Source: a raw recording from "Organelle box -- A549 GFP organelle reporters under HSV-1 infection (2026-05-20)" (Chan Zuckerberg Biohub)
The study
Live human lung adenocarcinoma A549 cells, each well carrying one GFP-tagged organelle marker, were left uninfected or infected with mCherry-tagged herpes simplex virus 1 (HSV-1) at MOI 3 and filmed on a spinning-disk confocal. The collection allows organelles, cell shape and nuclei to be compared with and without infection.

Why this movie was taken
It is one of 9 uninfected control fields (well A4) for the VPS35 marker; 16 infected fields come from well B4. No virus was added here. Four panels show one field: top left, VPS35-GFP (retromer / endosomes), a maximum projection that may not span the whole cell depth; top right, label-free phase, one plane; bottom left, the virus's mCherry channel, which would fill infected cells, one plane; bottom right, Hoechst (DNA), one plane. There are only 8 frames, at 0, 3, 6, 9, 12, 15, 18 and 21 h after virus was added to the infected wells; cells can move, divide or detach unseen between frames. Scale 0.349 µm per pixel. Fluorescence has fixed contrast and gamma 0.7, and the brightest parts can saturate. Bleaching, drift and focus are uncorrected. Fields of one well may overlap and are not independent replicates. The field was not chosen for what it shows and may be uneventful.

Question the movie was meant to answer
Without virus, what do the VPS35-GFP signal, the cells and their nuclei do over 21 h, as a baseline for the infected wells?

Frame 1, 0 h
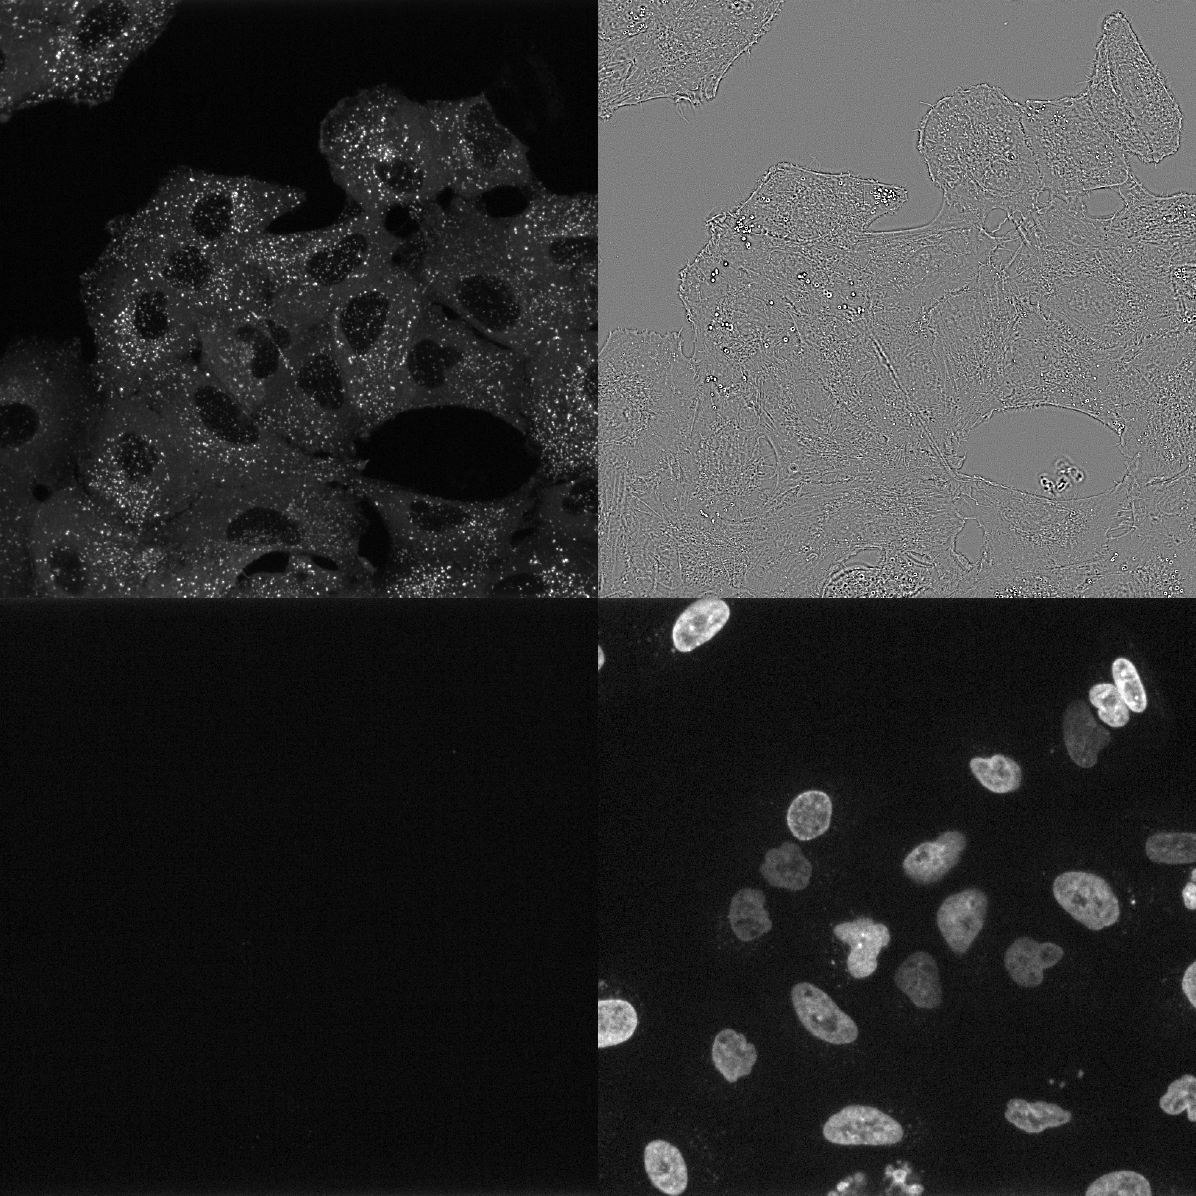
VPS35 is the scaffold of retromer (VPS35-VPS29-VPS26), which cycles between the cytosol and endosomes and, with sorting nexins, retrieves cargo such as the glucose transporter GLUT1 to the plasma membrane instead of letting it go to lysosomes; its part in returning CI-MPR to the Golgi is disputed [PMC7420817]. These A549 cells keep both pools: VPS35-GFP marks many small puncta, most likely retromer-bearing endosomes, over a dimmer cytosolic haze that is excluded from the nuclei. The puncta spread to the cell margins and crowd beside the nucleus in some cells, as endosomes often do near the microtubule-organizing centre.

The cells are flat and joined in an incomplete epithelial sheet, with free edges and gaps into which they could spread. A cell at the upper edge of the sheet, with two bright, closely apposed nuclei, shows almost no GFP, so expression is not uniform. Most nuclei are interphase ovals; several are lobed, which is common in aneuploid cancer lines, and I see no clear mitosis. One granular cell at the lower border has fragmented DNA and may be dying, although it keeps bright VPS35 puncta and haze.

The mCherry channel is essentially empty, as expected without virus. The following 21 h will show how much endosome redistribution, migration, division and death occur without HSV-1.

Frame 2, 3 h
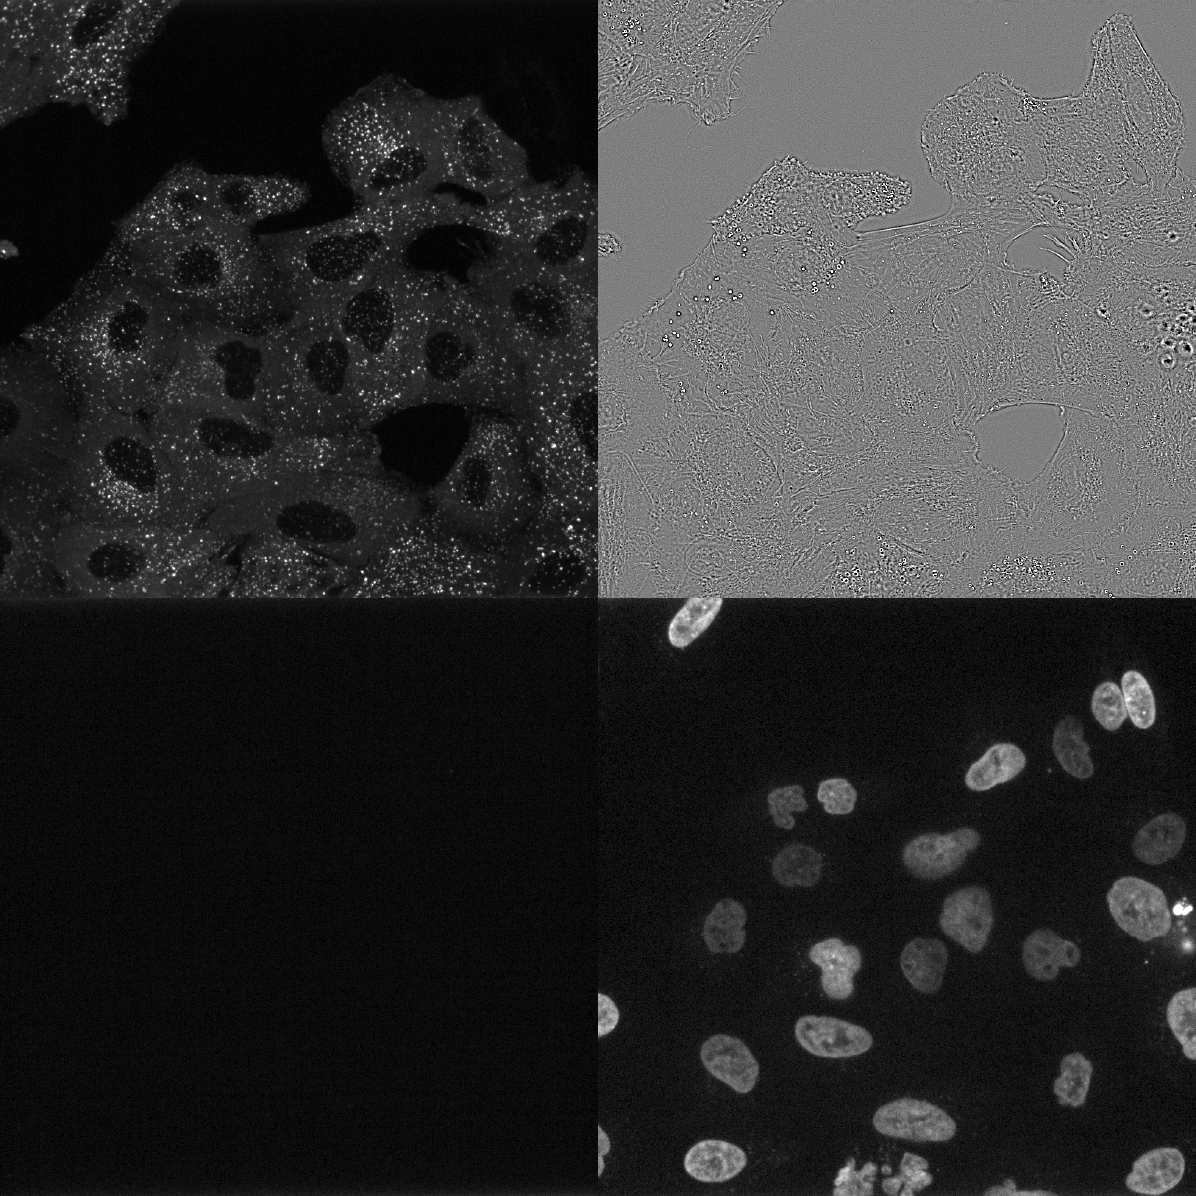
The sheet keeps proliferating and rearranging without virus. At its upper left edge, one round nucleus at 0 h is replaced by two smaller nuclei, most likely after an unseen mitosis. VPS35-GFP puncta lie around both, so each daughter probably inherited retromer-bearing endosomes.

Cells also spread into free space. One has moved into the large gap from its lower right side, narrowing it, and the left margin has advanced to close a notch. Elsewhere neighbours have pulled apart, opening a hole crossed by thin strands, probably retraction fibres, so closure is local rather than uniform.

At the right border, compact, intensely Hoechst-positive bodies lie among phase-ringed vesicles, perhaps apoptotic remnants, settled or engulfed. The cell with fragmented DNA now looks flatter, with VPS35 puncta around two clusters of nuclear lobes; multinucleation, perhaps after a faulty mitosis, now seems likelier than the death I suggested.

The punctate and cytosolic VPS35 pools are otherwise maintained, and mCherry stays empty.

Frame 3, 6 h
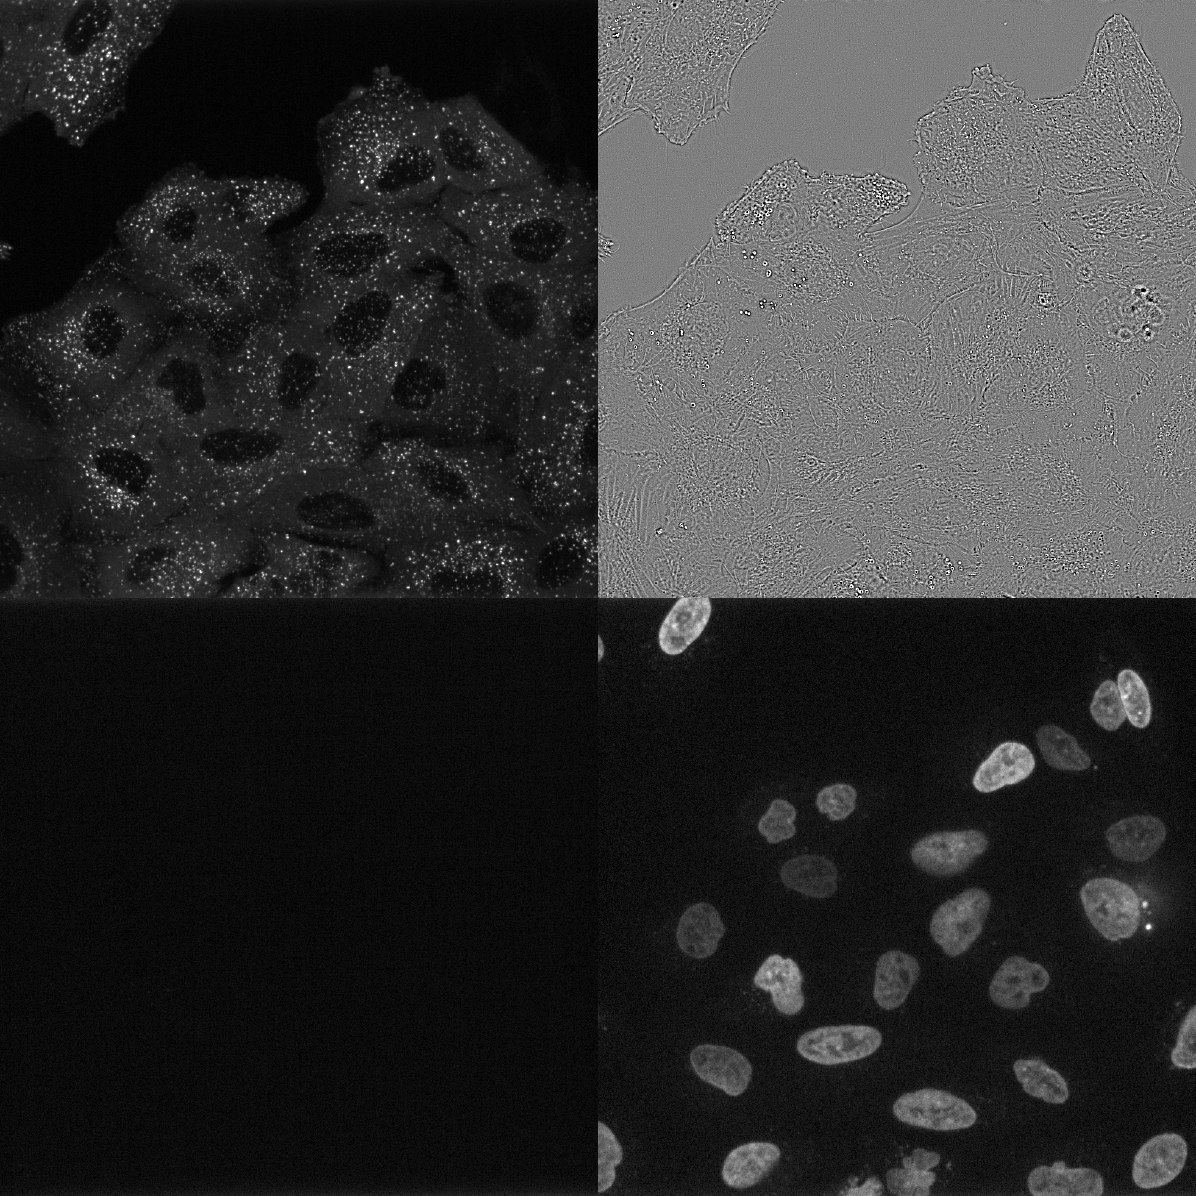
The sheet is now sealing its internal gaps by cell spreading. Both openings seen at 3 h, the large lower one and the one crossed by strands, are covered by cell material in phase. VPS35-GFP is still sparse there, as expected if thin lamellae arrived ahead of most endosomes and cytosol. The left margin and the separate island at upper left also advanced into free space. I see no mitotic figure or clear new nuclear pair, so migration and flattening probably did most of this.

Near the right border, the phase-ringed vesicles have shifted in the same direction as the adjacent nucleus, favouring engulfed or attached remnants over loose debris. Their Hoechst-positive bodies are smaller and fewer, perhaps because the cell is digesting them, though a focus change could do the same.

In the uppermost GFP-positive cell, the cluster of VPS35 puncta beside the nucleus has loosened and spread outward, so endosomes reposition without virus. The lower multilobed nuclei remain fragmented but not visibly more condensed, again arguing against rapid death. mCherry stays empty.

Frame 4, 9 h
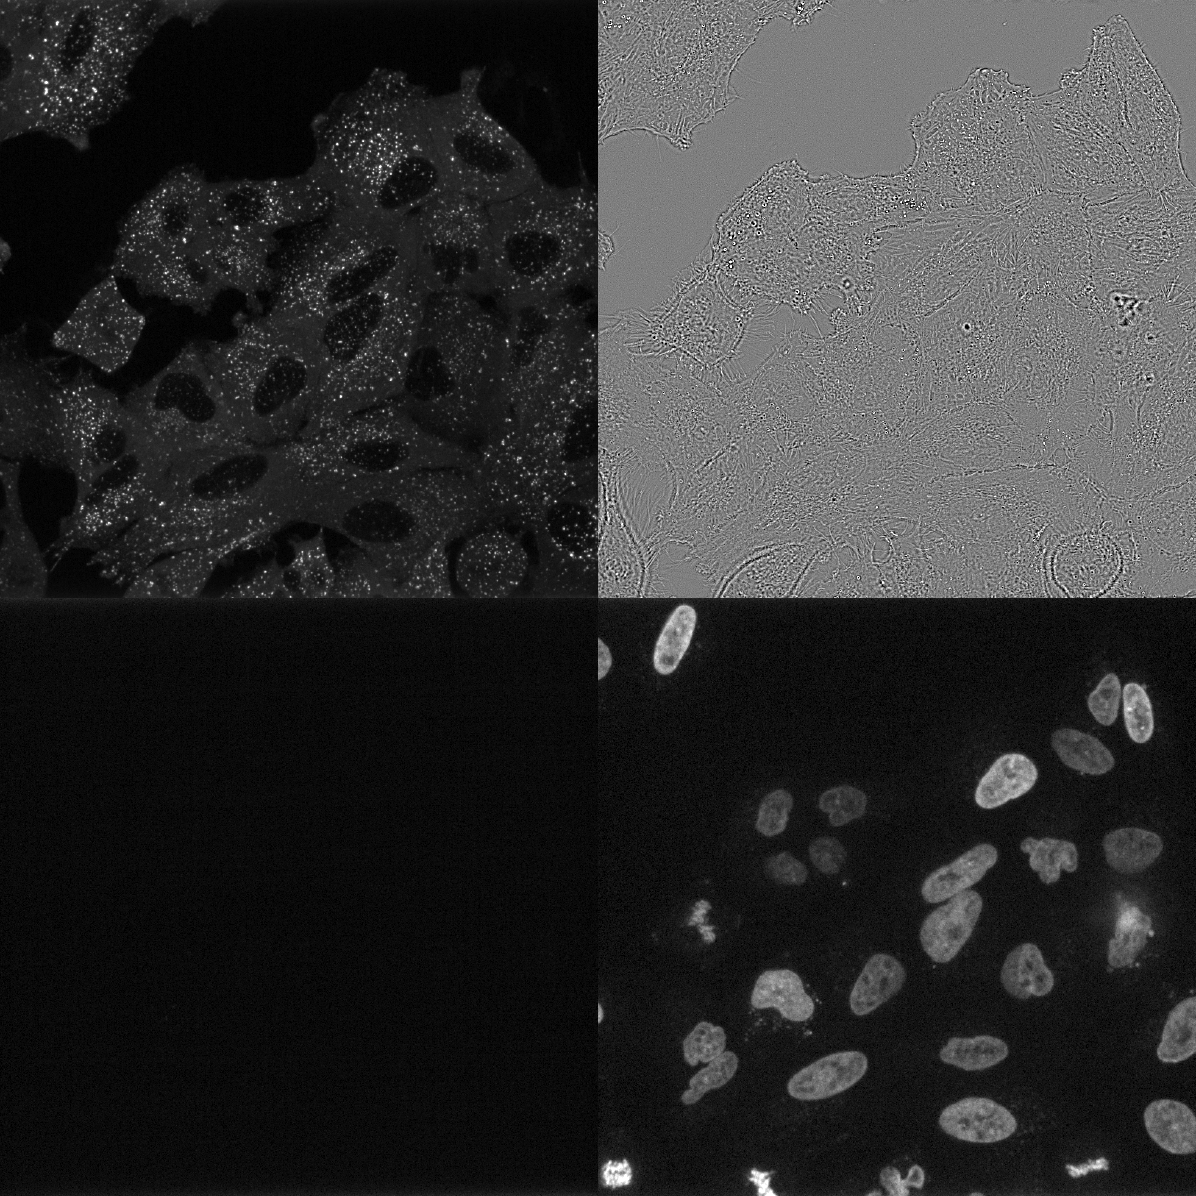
Four cells of the sheet are in mitosis at once without virus. Their nuclei have become condensed, irregular or plate-like chromatin, consistent with prometaphase to metaphase: three along the lower border, at least two in rounded cells with phase-bright edges, and one at the left in a retracted but still angular cell. In that cell and the lower right one, VPS35-GFP fills the former nuclear area, as expected after envelope breakdown. Their puncta persist and scatter through the cell, so retromer probably stays on endosomes in mitosis.

Two small, dim nuclei replace one in the upper left cluster, and a close pair replaces one near the lower left; both probably divided unseen. The large nucleus beside the phase-ringed vesicles is gone; a smaller, distorted one lies there and a lobed one has appeared nearby. At about 236 and 222 µm², against 366 µm² before, they are most likely its daughters, though damage to the first is possible because the remnants' glow overlies it.

Rounding and retraction have probably helped reopen gaps around the left mitotic cell and at lower left, so the earlier sealing was not permanent. mCherry stays empty.

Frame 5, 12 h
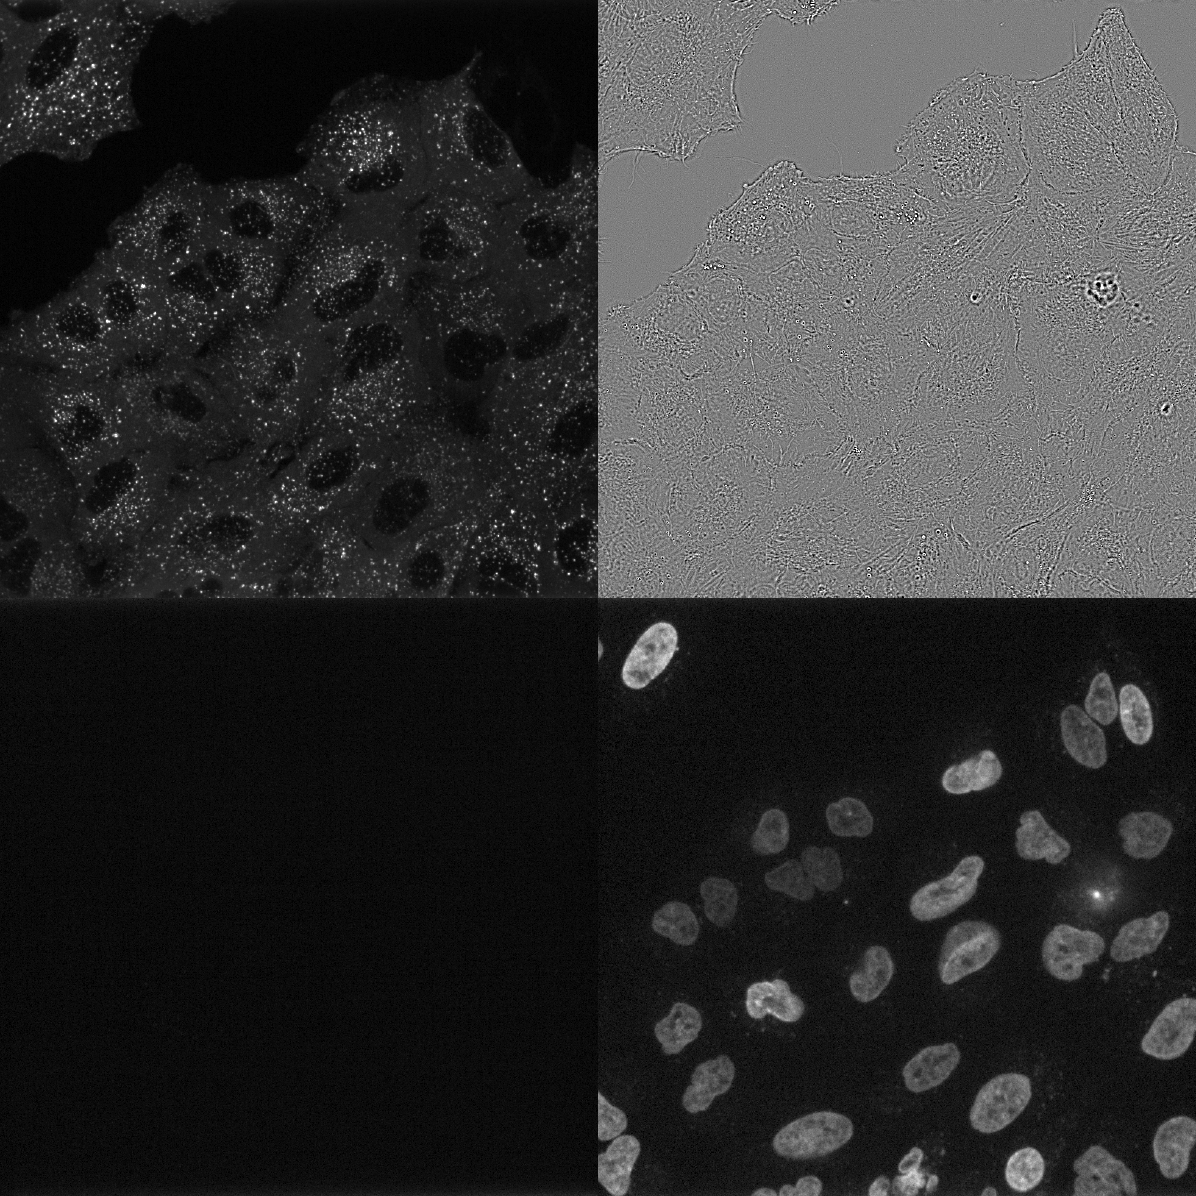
The divisions seen at 9 h have finished, and the sheet has closed around the new cells. The left mitotic cell is replaced by two interphase nuclei, and a pair has replaced the chromosomes at the lower left corner. The middle figure on the lower border also has likely daughters, partly cut off by the image edge. The lower right one is unresolved: a compact round nucleus and a larger, creased one lie there, but the first is about twice as Hoechst-bright, a larger mismatch than in the left and corner pairs. Its plate lay roughly parallel to the border, so a daughter may be outside the field, or the creased nucleus may be two overlapping daughters. VPS35-GFP is again excluded from the left and corner nuclei, as expected once envelopes re-form, and puncta surround both members of each pair, so both daughters probably received endosomes. No mitotic figures remain.

Respreading daughters and neighbours have covered the left and lower-left gaps, so those openings were temporary. In the uppermost GFP-positive cell, VPS35 puncta have regathered beside an indented nucleus, showing that endosome clustering is reversible without virus.

Near the right border, the vesicles now form a compact cluster around one Hoechst-positive body, apart from a smooth oval nucleus. If this is the distorted nucleus from 9 h, its recovery argues against damage. mCherry stays empty.

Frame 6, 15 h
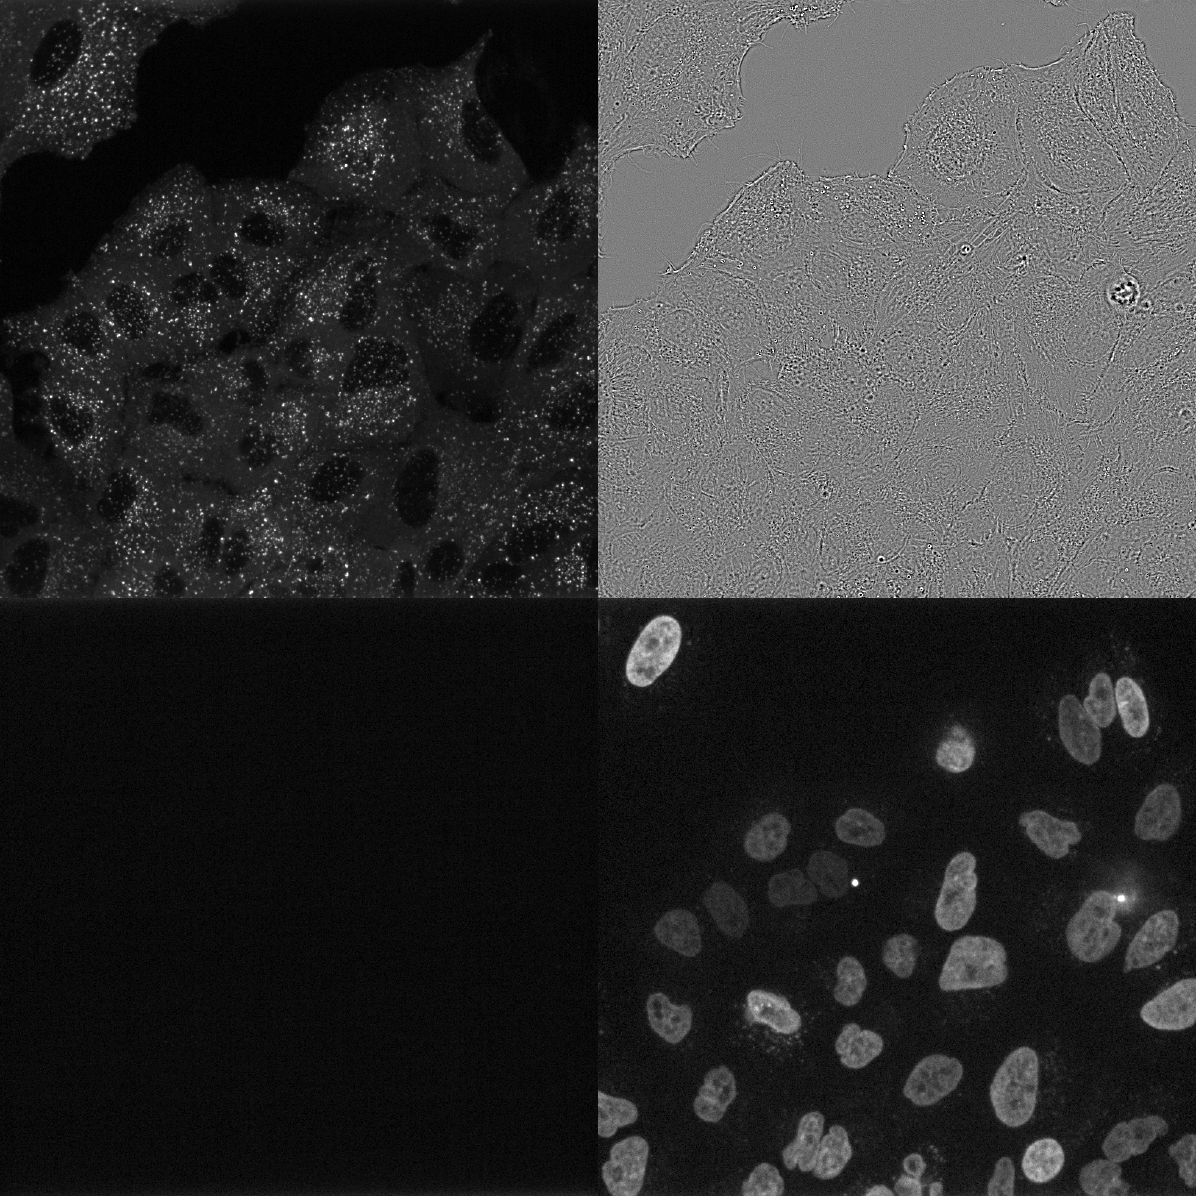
The sheet keeps adding cells without virus, while its free edge and the island at upper left gain little ground, so this interval is more densification than spreading. A large oval nucleus near the lower border is replaced by two smaller, touching ones, and the kidney-shaped nucleus near the centre by two small nuclei, most likely two unseen mitoses. VPS35 puncta surround both pairs. Near the lower right corner, the large creased nucleus gives way to two of similar brightness, either a third division or overlapping nuclei that moved apart. A lobed nucleus just below the central pair has no clear source; it could have migrated in or entered the focal plane.

Nuclei also change shape without dividing: the creased one right of centre has probably unfolded into a broad, smooth one. In the uppermost GFP-positive cell, the nucleus looks smaller and blurred, and both puncta and cytosolic VPS35 haze cover its former VPS35-poor area. The nucleus may have tilted beneath the endosomes, since the cell stays flat and its chromatin is not clearly condensed, but lost exclusion would equally fit early mitosis.

The vesicle cluster has moved with its neighbouring nucleus and now abuts it, again favouring engulfed or attached remnants. mCherry stays empty.

